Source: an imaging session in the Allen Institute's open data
# VIP cells in a mouse that quit: their level follows running, and pictures hold them down

About 41 minutes into an hour-long visual task, this mouse stopped working. For the next 11 minutes it licked once, let 64 chances of water pass, and alternated between long runs and complete stillness. The pictures kept flashing as before. The same 110 VIP interneurons of its visual cortex can therefore be compared under one stimulus in three states: working, running idly and resting.

The cells became about twice as active when the mouse gave up, and their rate of calcium events differed elevenfold between rest and running. Yet when a picture failed to appear, they rose by a similar amount in all three states. In this animal they behaved like a population that locomotion pushes up over seconds and that pictures hold down.

## The cells and the experiment

VIP cells are inhibitory neurons named for the vasoactive intestinal peptide they make. Other work has shown that they inhibit somatostatin interneurons, which in turn inhibit the dendrites of pyramidal cells. Active VIP cells can thus loosen a brake on the cortex. Somatostatin cells inhibit them in return. VIP cells are known to be recruited by locomotion and suppressed by high-contrast patterns (eLife 2020, PMC7591255). In the task used here, novel images drive them, whereas familiar images suppress them and leave them to climb during the gaps (eLife 2020, PMC7043888).

The mouse, a male of 203 days, stood head-fixed on a running disc. One of eight natural images flashed for a quarter of a second every three quarters of a second, with grey between. Each image repeated many times, and licking after a change of image earned water. The flash was omitted 167 times. These images were the mouse's second set, and this was its fifth session with them. Five minutes of grey screen came before and after the task, and a short repeated film ended the session.

Two-photon imaging of the calcium indicator GCaMP6f followed 59 cells in primary visual cortex (V1) and 51 in the neighbouring lateromedial area (LM), in seven planes 73 to 276 µm deep. Below, "signal" is the percentage by which fluorescence exceeds a cell's quiet baseline, and "points" are differences in that percentage. An "event" is a detectable calcium transient, probably several spikes.

Even while working, the mouse relied heavily on guessing. It began a bout of licking about every 3.7 seconds. It responded to 52 of 58 real changes, but also to 55% of unchanged flashes that came after a similar wait. In the last eight minutes of the task it worked on and off. "Running" and "resting" refer to periods after it first quit.

## Running recruits nearly every cell, but slowly

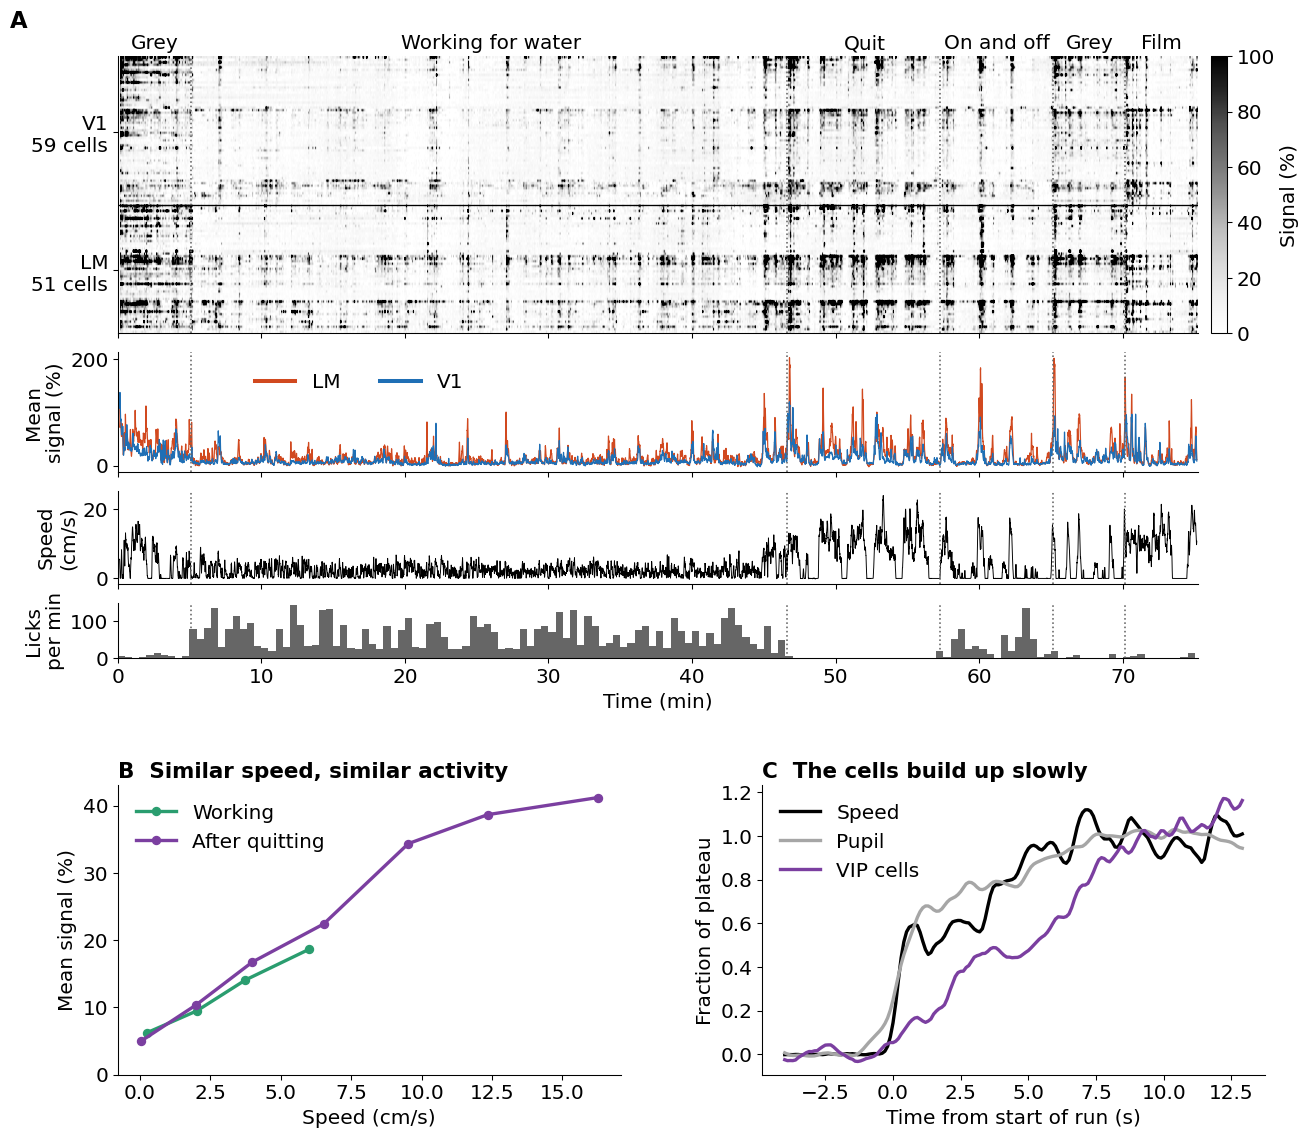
The mean signal was 11% while the mouse worked and 24% during the 11 minutes in which it ignored the task (panel A). Locomotion accounts for most of the difference. The working mouse mostly shuffled forward in short steps. Later, the cells averaged 5% at rest and 34% during runs, or about 1 and 11 events per cell per minute. Of the 110 cells, 104 were significantly more active in running than at rest.

At equal speed, working made little difference (panel B). At 2 cm/s the signal was 9.5% before the mouse quit and 10.3% afterwards, although such slow movement was then rare and came mostly in the on-and-off period.

Running cannot be separated here from the arousal that accompanies it. The pupil tracked the cells at least as well as speed did, with correlations of 0.50 against 0.29 during work and 0.57 against 0.54 in the idle minutes. Its absolute size was a poorer guide. The resting mouse had a pupil about 14% wider than the working mouse and less than half the VIP signal, but the resting pupil itself widened by 38% between the start and end of the session.

The cells lagged well behind the legs (panel C). In the first two seconds of 16 runs from standstill, speed had already covered 50% of its eventual rise and the pupil 59%, but the cells only 16%. In the median run, speed and pupil reached halfway in about half a second, and the cells in about three seconds. The mouse's gradual acceleration does not explain this. At a matched speed of about 6 cm/s, the signal was 15% early in a run and 34% from the sixth second on, and it was higher later in 13 of the 15 runs that could be compared.

Acetylcholine is a likely source of the drive, since stimulating the basal forebrain excites VIP cells through nicotinic receptors, with a high threshold (Frontiers in Systems Neuroscience 2013, PMC3540901). My guess is that the delay reflects a modulator building up, or VIP cells gradually winning their contest with somatostatin cells. Calcium accumulating in the cell bodies may contribute, although the same cells could rise and fall within a second when a flash was omitted.

## The population breaks into brief surges

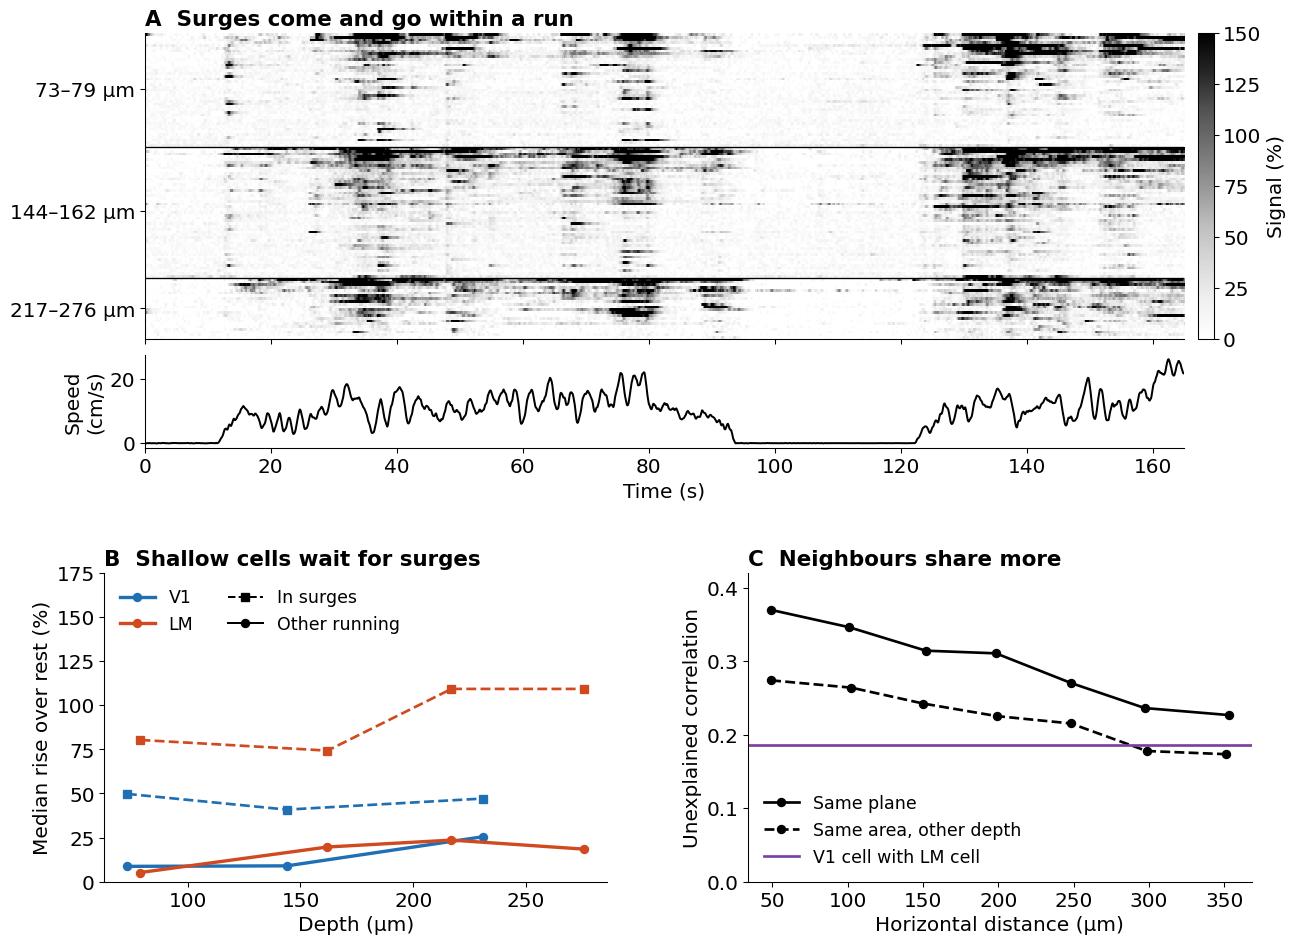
Most cells were sparsely active. The median cell produced three events per minute during the task, and these came in clusters, with 41% following the cell's previous event within a second.

Now and then much of the population came on together (panel A). These surges were the top end of a continuous range of fluctuations. Counting one whenever at least half the cells of one area exceeded a 50% signal, there were 41 in the 70 minutes from the start of the task. They lasted a median of 1.3 seconds and at most 14. They filled 2% of the time but held 26% of all activity, measured as summed event size. Shifting the cells' running-time records against one another never produced one.

Movement made surges likely without guaranteeing them. The mouse was moving during 88% of them, against 58% of the time overall, yet they filled only 9% of its running time during the flashes. Speed was only a little higher inside them than in other running, 13 against 11 cm/s. Speed and pupil together predicted 43% of the variance of the population signal in held-out minutes, and rapid brain motion about 6%.

The two areas largely rose and fell together, with a correlation of 0.76. Only 9 of the 41 surges crossed the threshold in both, but the other area was usually far above its normal level too. On top of this, neighbours shared some activity of their own. With the effects of behaviour, images and motion set aside, cells less than 100 µm apart horizontally still correlated at 0.30. Cells more than 300 µm apart correlated at 0.19, no more than a V1 cell did with an LM cell (panel C). The decline also held between different depths, and after stronger removal of background fluorescence. A shared drive thus seems to carry local patches of activity a few hundred micrometres wide. Patchy input could produce them, and so could mutual reinforcement, as some VIP cells release acetylcholine onto one another (eLife 2020, PMC7360370).

The shallowest cells depended most on surges (panel B). Running outside surges raised the median cell at 73–79 µm by only 6 points, against 24 points for cells below 200 µm. Surges raised the two groups about equally, by 71 and 79 points. Most shallow VIP cells may therefore need a stronger drive before they fire. The comparison with deep cells is uncertain, however. Only 22 were found, in dimmer images, and strongly running-driven cells were about as numerous per plane at both depths, so quiet deep cells may simply have been missed.

## Pictures hold the cells down

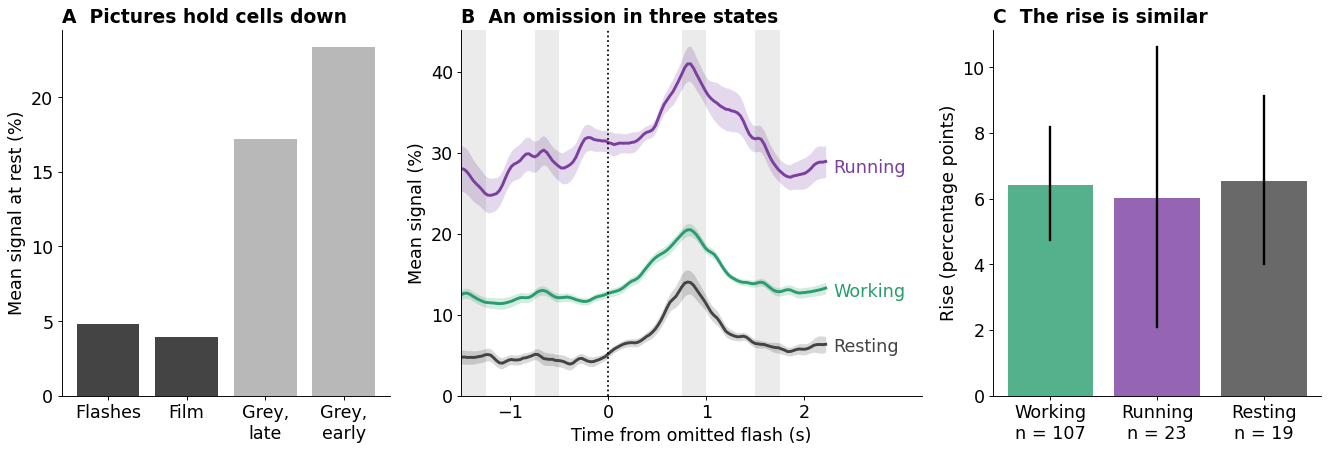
A blank screen was a better stimulus for this population than the task images. In the motionless mouse, the signal averaged 5% during the flashes and 4% during the film, but 17% on the grey screen that came between them (panel A). The event rate was five times higher on grey than during flashes, and 97 of the 110 cells had a higher signal. The grey screen before the task gave 23%, so the order of the blocks and slow drift are poor explanations. When the flashes first began, the signal fell from about 23% in the preceding minute to less than half that in the following one, with almost no change in speed or pupil.

The contrast was much less clear in running. At 10 to 11 cm/s, the signal was 34% during flashes and about 37% on the early grey screen. The late grey screen gave 52%, but from only a minute of running, and 39% without one large surge. The film held the running signal lower, at 23%, and its content mattered. At similar running speeds, the cells averaged 38% in one stretch near its end and 12% in a stretch in the middle, a difference that recurred on each repeat the mouse ran through.

The probable mechanism is that pictures excite pyramidal and somatostatin cells, and the somatostatin cells then inhibit VIP cells. Somatostatin cells do respond strongly to the images in this task (iScience 2025, PMC11787536), but none was recorded here.

## An omitted flash lifts the cells whether or not the mouse is working

When a flash was left out, 70 of the 110 cells rose significantly, in similar proportions in the two areas, and 4 fell. The population climbed through the lengthened gap and turned down within about a tenth of a second of the next picture (panel B). Single omissions were sparse affairs, with a detectable event in a median of only seven cells.

The rise was 6.4 points while the mouse worked, 6.0 while it ran and 6.5 while it rested (panel C), although it started from very different levels. The 95% intervals were about 5–8, 2–11 and 4–9 points, so modest differences could be hidden. At rest the population rose on 17 of 19 omissions, with no consistent change in pupil or brain position. The working mouse did react to omissions, licking after the next flash 47% of the time against 17% after ordinary flashes. The cells rose about equally whether or not it went on to lick.

The simplest reading is that the cells were escaping from suppression. At rest, an omission took them to 14%, close to the 17% they held on a continuously grey screen, although they were still rising when the next picture arrived. The cells that gained most from continuous grey also tended to gain most from omissions (rank correlation 0.43, or 0.32 allowing for each cell's overall activity and running response). Electrical recordings in this task have likewise shown visual cortex ramping straight through the time of the missing image (Science Advances 2025, PMC12094227).

One observation fits less well. The climb in LM appeared to pause and then steepen about 0.3 seconds after the flash was due. A separate signal of violated expectation remains possible, and varying the length of the gap would test it.

## LM cells climb between flashes while V1 cells are divided

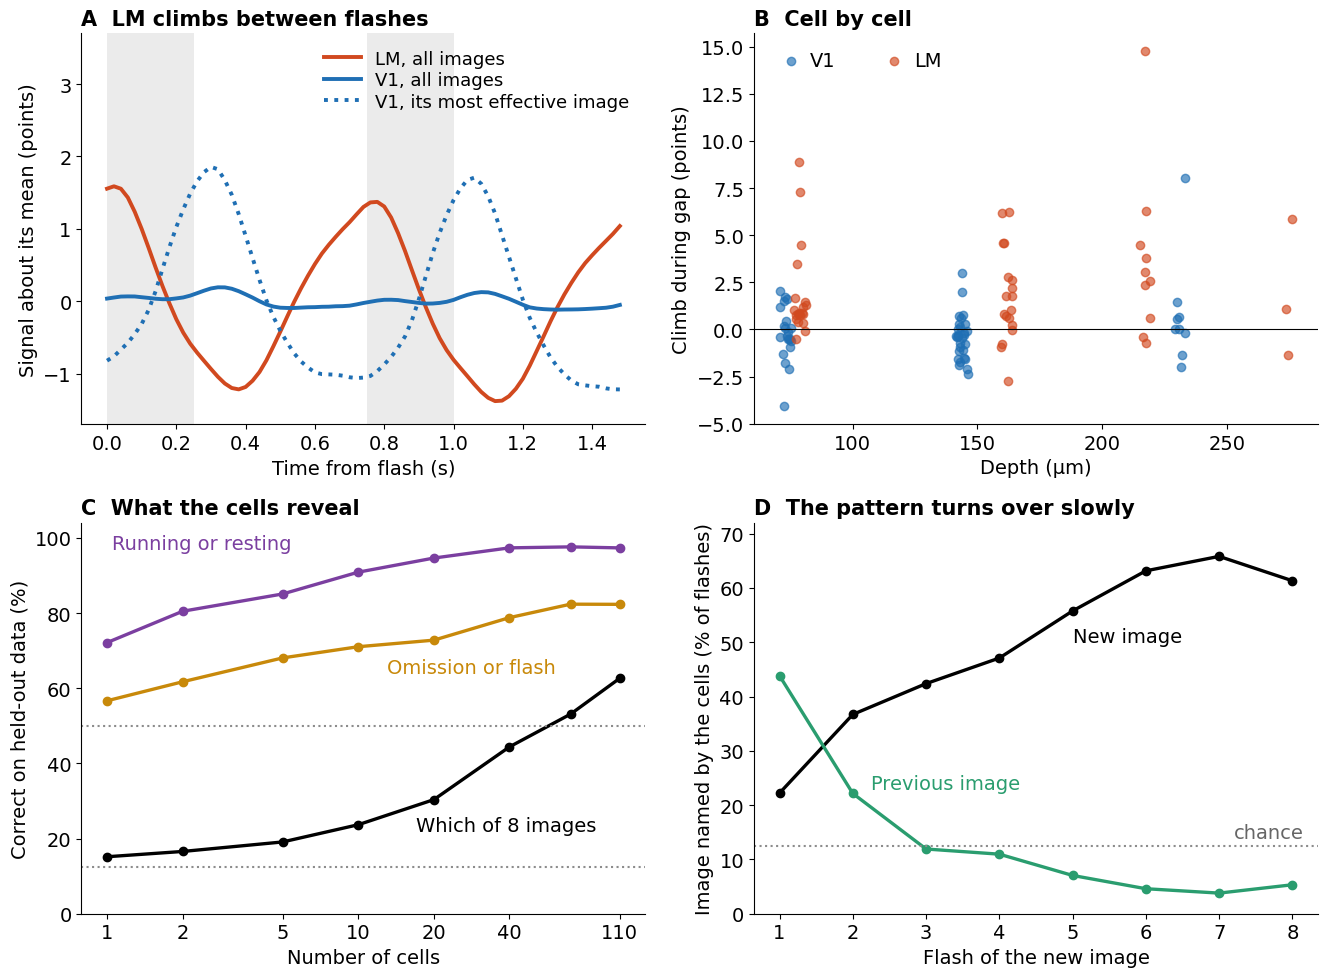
The two areas treated the ordinary rhythm of flashes differently (panels A and B). In LM, 38 of 51 cells climbed significantly during the half-second gap and 4 fell. The area's mean rose by 2.1 points before each picture, and its event activity dropped to less than a third of its peak within about 0.15 seconds of the picture's onset. In V1, only 13 of 59 cells climbed and 23 fell, which left the average nearly flat. The contrast held at matched depths: 16 of 20 cells climbed in the shallowest LM plane, and 6 of 21 in the shallowest V1 plane. It was present with or without correction for background fluorescence.

Pictures excited 16 V1 cells but only 3 LM cells. Fourteen of these 19 were significantly excited by just one of the eight images, and for most it was the same image (dotted line in panel A). The other seven images together excited only about seven V1 cells. In this fifth session, then, LM showed the pattern known for familiar images. V1 showed the image-driven pattern known for novel ones mainly for a single picture, which may simply have placed an effective feature in the part of the scene these cells viewed.

The area difference also depended on state. The LM climb grew from 1.2 points at rest to 5.9 in running, whereas V1 climbed by 0.9 at rest and fell by 0.7 in running. Each area was sampled at a single site, so this may be a difference between sites and not between areas. A study pooling many sessions with familiar images found no significant difference between the areas' VIP responses (PMC11787536).

## Each image sets up a slow pattern across the population

Behavioural state was spread so widely that five randomly chosen cells told running from resting with 85% accuracy on held-out data (panel C). Telling an omission from a flash took about 40 cells to reach 80%. Image identity was spread more thinly. Once an image had been repeated several times, ten cells named it on 24% of flashes, 40 cells on 44% and all 110 on 63%, where chance is 12.5%. Speed, pupil and gaze together managed only 17%. LM did as well as V1, at about 50% each, although pictures excited few of its cells. The information lay mainly in each cell's sustained level across flash and gap, which probably reflects how strongly each image suppresses it.

Accuracy depended on the cells being active more than on the mouse doing the task. It was 65% during work, 70% during idle running and 33% at rest. A nearly silent cell has little activity for a picture to shape, or at least little that calcium imaging can see.

The pattern took seconds to form (panel D). On the first flash after a change, the cells named the new image only 22% of the time and the previous one 44%. The new image took the lead on its second flash and reached full accuracy around its sixth, nearly four seconds after the change. Lingering calcium probably explains much of the old image's persistence, and it may slow the build-up as well.

The pattern likewise outlasted the picture on omissions. The cells still identified the preceding image on 37% of them, 0.9 to 1.3 seconds after it had left the screen, mostly as a fading remnant of their earlier activity. New events during the omission gave 22%, modestly but reliably above shuffled data, while behaviour alone was at chance. Earlier work describes the VIP omission response as carrying no image identity (PMC11787536). The trace found here is weak and need not be a prediction, because each image could simply leave a different set of cells recovering from inhibition.

## A change of image lifts the cells when the mouse is active

The few cells that pictures excited responded more when their image followed a different one. Their response was 7.9 points on its first flash and 4.4 on repeats.

The extra activity was not confined to them. Within 0.3 seconds, a change of image added 3.4 points to the whole population while the mouse worked, about half as much as an omission. It added about the same during idle running (95% interval 1.8 to 5.0), when changes went unanswered and unrewarded. Mistaken licks at repeated images added only 0.2 points. The early response therefore appears to be visual. Unlike the omission response, it was absent at rest (0.2 points, interval −0.6 to 1.0). Excitatory inputs that adapt to a repeated image could produce it, and so could weaker suppression by a new one.

## What this suggests about the circuit

In this one mouse, VIP cells were most active when the animal had been running for several seconds. They were nearly silent when it sat still in front of pictures, and an empty screen was then enough to triple their signal. Working for water added little to their overall level. If they act on their targets as other studies indicate, the cortex here was released from inhibition mainly during sustained locomotion, most strongly in brief surges, and when pictures were absent. That consequence is an inference, because only the VIP cells themselves were observed.

